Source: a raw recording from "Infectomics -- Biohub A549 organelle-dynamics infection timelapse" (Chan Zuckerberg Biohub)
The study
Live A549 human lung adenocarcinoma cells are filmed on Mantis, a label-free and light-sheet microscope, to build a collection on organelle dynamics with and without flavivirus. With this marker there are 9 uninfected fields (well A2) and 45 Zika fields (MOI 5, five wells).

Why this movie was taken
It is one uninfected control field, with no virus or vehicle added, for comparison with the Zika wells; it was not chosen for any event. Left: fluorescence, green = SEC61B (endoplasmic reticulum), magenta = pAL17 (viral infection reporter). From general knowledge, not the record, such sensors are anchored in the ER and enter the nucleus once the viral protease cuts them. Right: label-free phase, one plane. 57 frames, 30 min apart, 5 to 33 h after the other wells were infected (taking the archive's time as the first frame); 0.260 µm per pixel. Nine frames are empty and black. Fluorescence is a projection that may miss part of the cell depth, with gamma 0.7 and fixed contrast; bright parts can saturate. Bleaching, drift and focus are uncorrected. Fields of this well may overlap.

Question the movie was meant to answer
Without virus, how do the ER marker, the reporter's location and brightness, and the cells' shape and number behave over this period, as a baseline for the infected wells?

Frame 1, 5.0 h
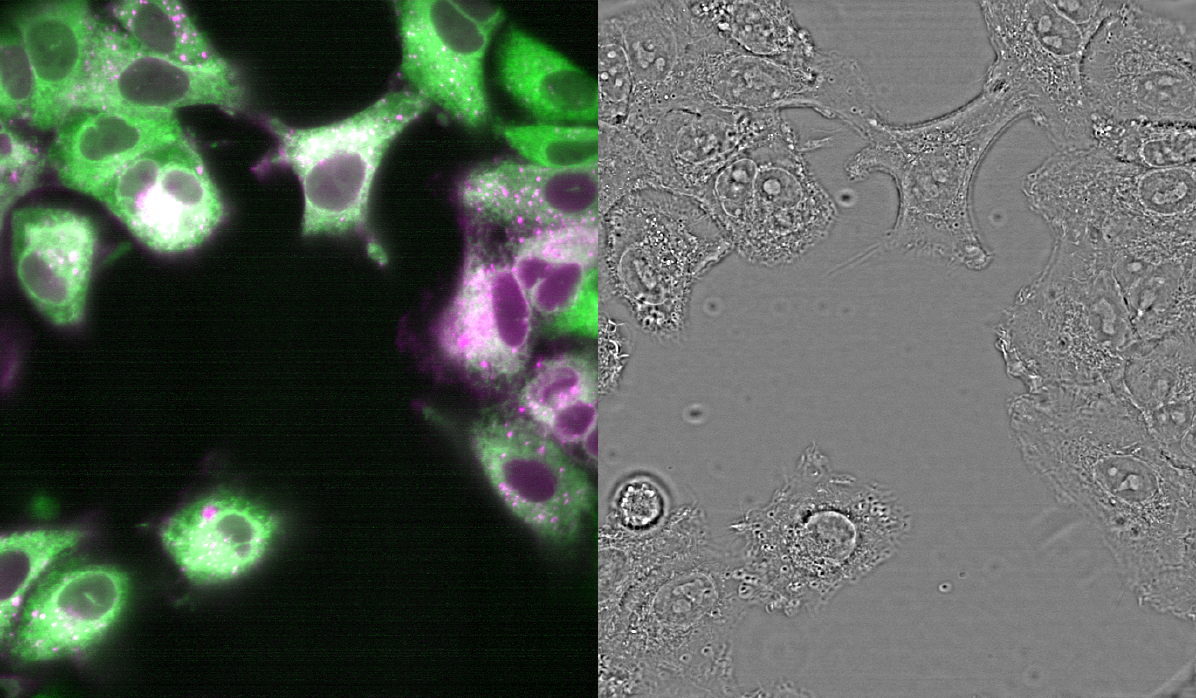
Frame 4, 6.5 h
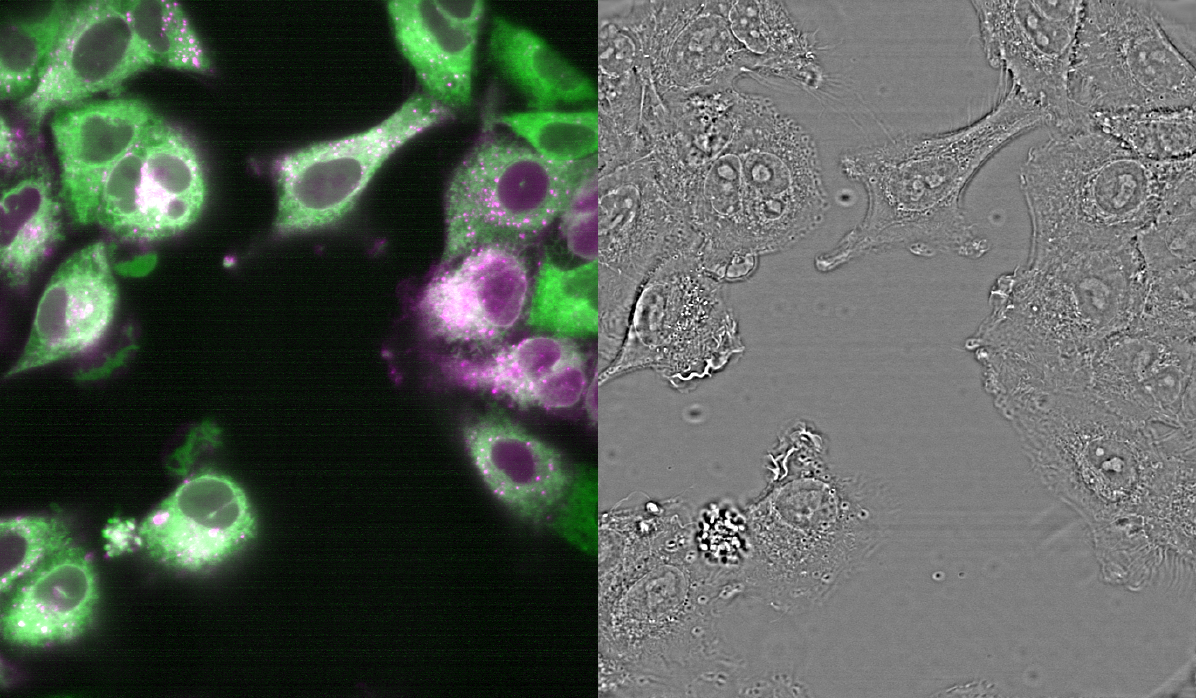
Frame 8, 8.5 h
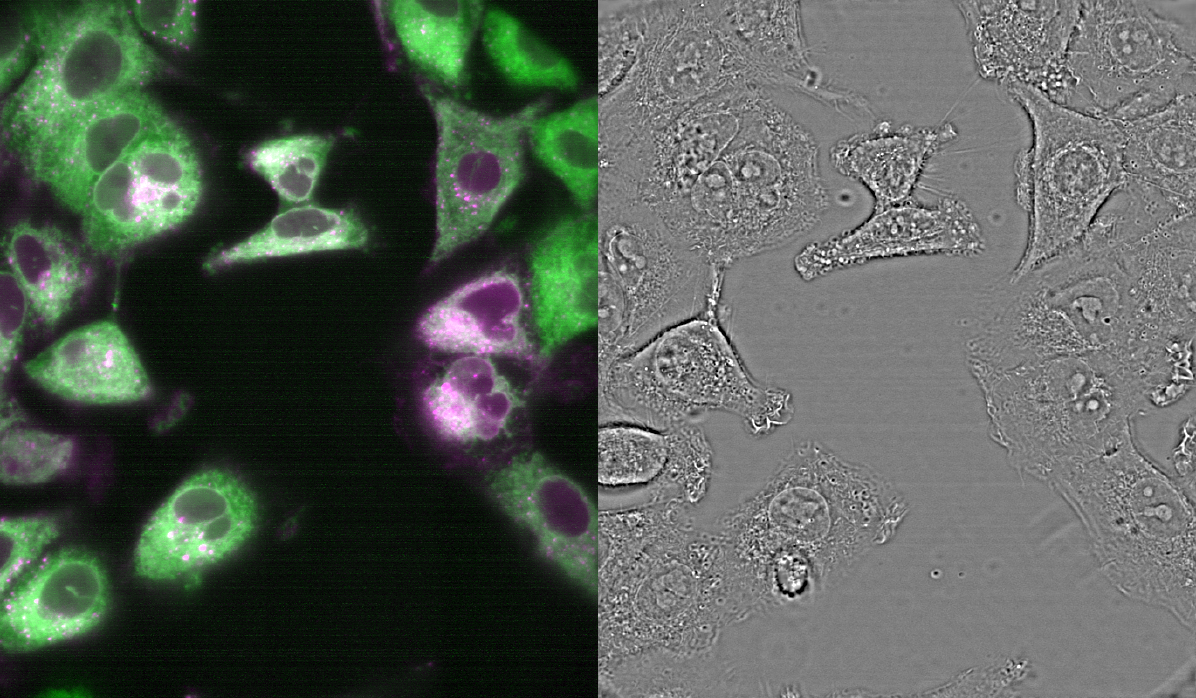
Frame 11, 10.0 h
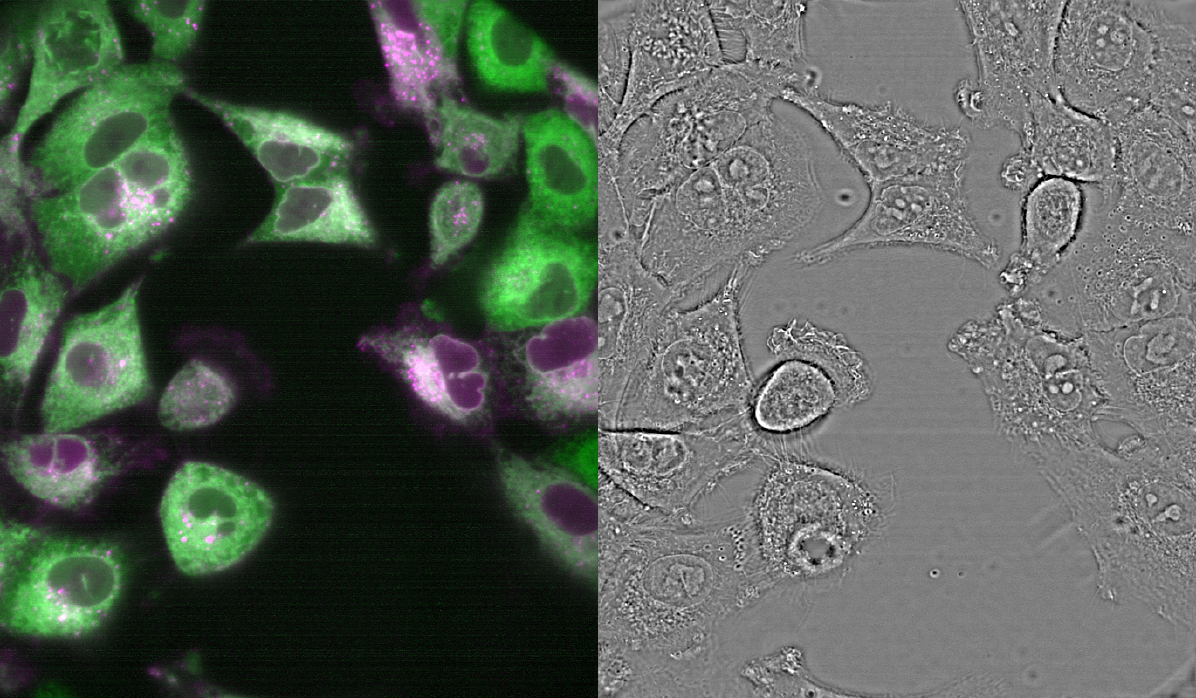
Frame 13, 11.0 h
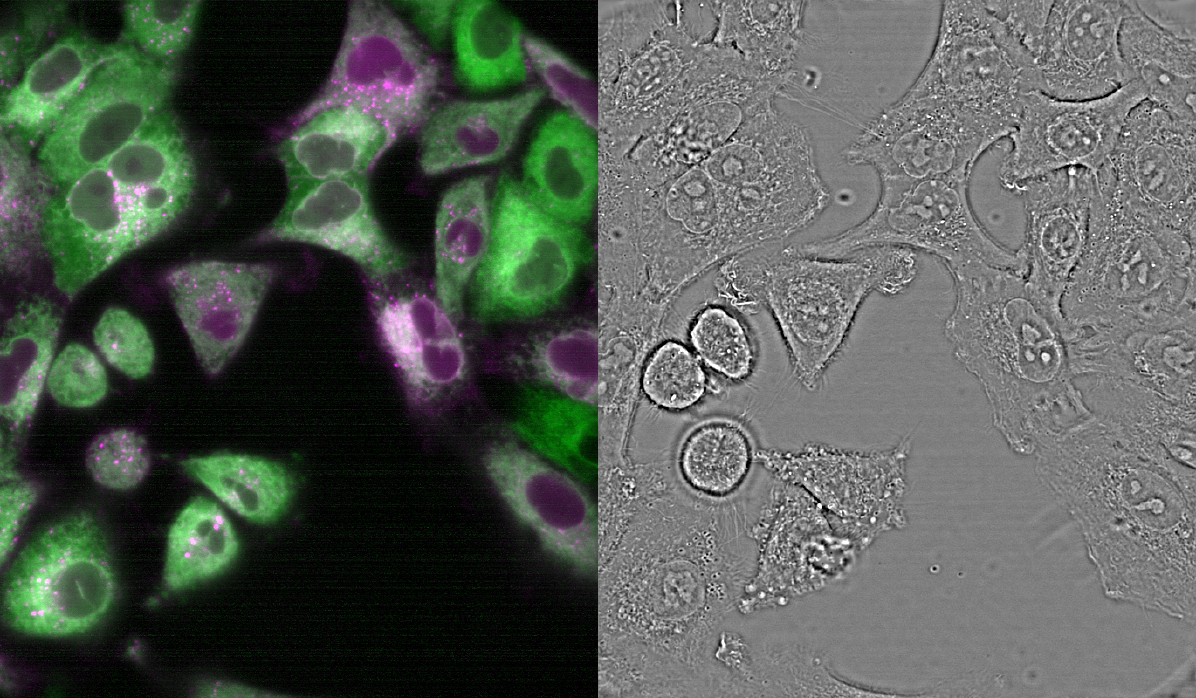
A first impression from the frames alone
Cells with nuclear pAL17 also carry pAL17 in ER-poor lamellae, suggesting one non-ER pool seen in two places. Faint pAL17 fringes extend past the SEC61B area in right-hand island cells at 5.0-8.5 h and in the migrating cell's ruffle at 9.5-11.0 h. These cells also have pAL17-positive nuclei. Lamellae and nuclei are both ER-poor but open to soluble protein. A small soluble pool would explain both places, and also the loss and return of nuclear contrast at mitosis. The notes treat the two signals separately. Plasma-membrane reporter could explain the fringes but not the nuclei. Only a few cells support the link.

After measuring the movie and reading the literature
Virus sensor also found at uninfected cell edges
In uninfected cells a viral sensor meant to sit in the endoplasmic reticulum is also faintly present in thin cell edges and in nuclei, but these movies cannot show whether the two signals are one pool of the protein or two.

What cannot be settled comes first. Whether the edge and nuclear signals are one pool needs surface staining, digitonin or single planes, none available here. My best imaging test, comparing smooth lamella with ruffle crests, failed its control: the contrast shrank or reversed when pixels were sorted by phase instead of by green, and moving ruffles are displaced by 5-12 pixels between channels that otherwise register. It is withdrawn.

The basic observation stands. The reporter pAL17 should sit on the endoplasmic reticulum (ER). At 5-10 h it is also in thin lamellae that phase confirms. An island cell's fringe measures 49 for pAL17 and 3 for SEC61B, above halo where a control existed. Its nucleus is about three times richer in pAL17 relative to SEC61B than its ER. Of 11 cells in four fields, all had pAL17-positive nuclei and 9 had a clear fringe. The migrating cell's nucleus could not be measured. Bright-green cells show SEC61B in the same places, so part of this follows expression.

Is it one pool? Fringe and nuclear intensities do not correlate (rho 0.12, nine cells). Their pAL17/SEC61B ratios do (rho 0.98), which favours a shared pool; but the fringe ratio also follows the ER ratio (0.87), as shared expression would predict. The partial correlation of 0.72 leaves room for a common soluble share.

Infection gives one more test. In 3 of 3 Zika-infected cells measured, nuclear pAL17 was 295-758 while the fringe stayed at 15-24; two uninfected cells at frame 20 had similar fringes (22, 24) but nuclei of 121-147. Nuclear gain is not matched at the edge. This argues against a constant shared pool, but imported, cleaved protein may partition differently. The decline of the fringe itself is explained by fading, since uninfected fringes fall too.

Thin fibres carry pAL17 in 5 of 8 tests and 0 of 6 empty lines. SEC61B was positive in 2 of 8 and too noisy to exclude in the rest. Rounded cells show no membrane rim, which goes against a surface pool.

I therefore lean to membrane-associated reporter outside the ER (45%), with a mixture (25%) or one soluble pool (20%) still open. Escape of tagged ER membrane proteins to the surface is known, as with emerin (PMC12393879). The nearest sensor paper, FlavER (PMC9640912), uses a transferrin-receptor anchor and mentions no lamellar signal in the passages read; pAL17's anchor is unknown. The useful point is modest: faint pAL17 outside the ER occurs without virus.

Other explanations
1. Mixture of soluble reporter in lamellae and membrane reporter: about 25%. For: both channels rise in ruffles, and the ratio correlation. Against: nothing direct; cannot be separated in projected 8-bit data.

2. One soluble pool in lamellae and nuclei (first reader): about 20%. For: fringe and nuclear M/G are within about threefold in all 9 cells and rank together (rho 0.98). Against: the fringe ratio also follows the ER ratio (rho 0.87), as shared expression predicts; intensities do not correlate; no fringe gain in 3 of 3 infected cells.

3. Peripheral ER with unequal reporter composition: about 5%. Against: fringes with almost no SEC61B.

4. Display, halo or between-channel movement making most of the fringe: about 5%. For: 5-12 px displacement of moving ruffles. Against: halo controls and near-zero green in island-cell boxes.

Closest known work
Nearest opened: PMC9640912 (FlavER). Same: ER-anchored flavivirus protease reporter with NLS, imaged live in mock and infected cells; it normalises nuclear reporter to the ER channel to account for non-specific nuclear fluorescence. It uses a transferrin-receptor transmembrane domain plus KDEL; whether pAL17 does is unknown. Different: U2OS cells; no lamellar or surface signal in the passages read. Left as new: only the description of pAL17 fringes in uninfected A549 cells.

PMC12336820 (opened). Same system with altered anchors; signals co-localise at the ER without active protease. No lamellar pool in the passages read.

PMC12393879 (opened). Same kind of escape: GFP-tagged emerin reaches plasma membrane and lysosome, and isolated transmembrane domains readily reach the plasma membrane. Different protein, no virus sensor.

PMC4372551 (abstract only): GFP-tagged full transferrin receptor is mostly at the plasma membrane.

PMC11203561 (abstract only): ER-to-nucleus sensor for a SARS-CoV-2 protease.

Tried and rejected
WITHDRAWN: sheet versus ruffle crest. Sorting lamella pixels by green gave M/G changes of 3.5- to 7-fold in four lamellae, which looked like two distributions. Sorting by green biases this. Sorting by phase texture cut it to 1.3- to 1.9-fold in four, one had no measurable green in the sheet, and one lamella went the other way (0.46 smooth, 0.56 rough); sorting by pAL17 gave little or no consistent change. Moving ruffles are also displaced 5-12 px between channels; after shifting, the contrast was smaller in most and inconsistent. Earlier, phase texture correlated about equally with both channels.

WITHDRAWN: the fall of the fringe from 56 to 24 in one infected cell as evidence; uninfected fringes at frame 20 are equally low (22-27), so fading explains it. What remains is the lack of gain.

Also: rounded-cell edges (no ring, slight outward pAL17 excess in some, less in others); cell borders (not decisive); column-averaged fibres (blur gradient). Misplaced ROIs in a check were redone or dropped. A check returned no output and was rerun as a check. The mitosis argument was not tested.

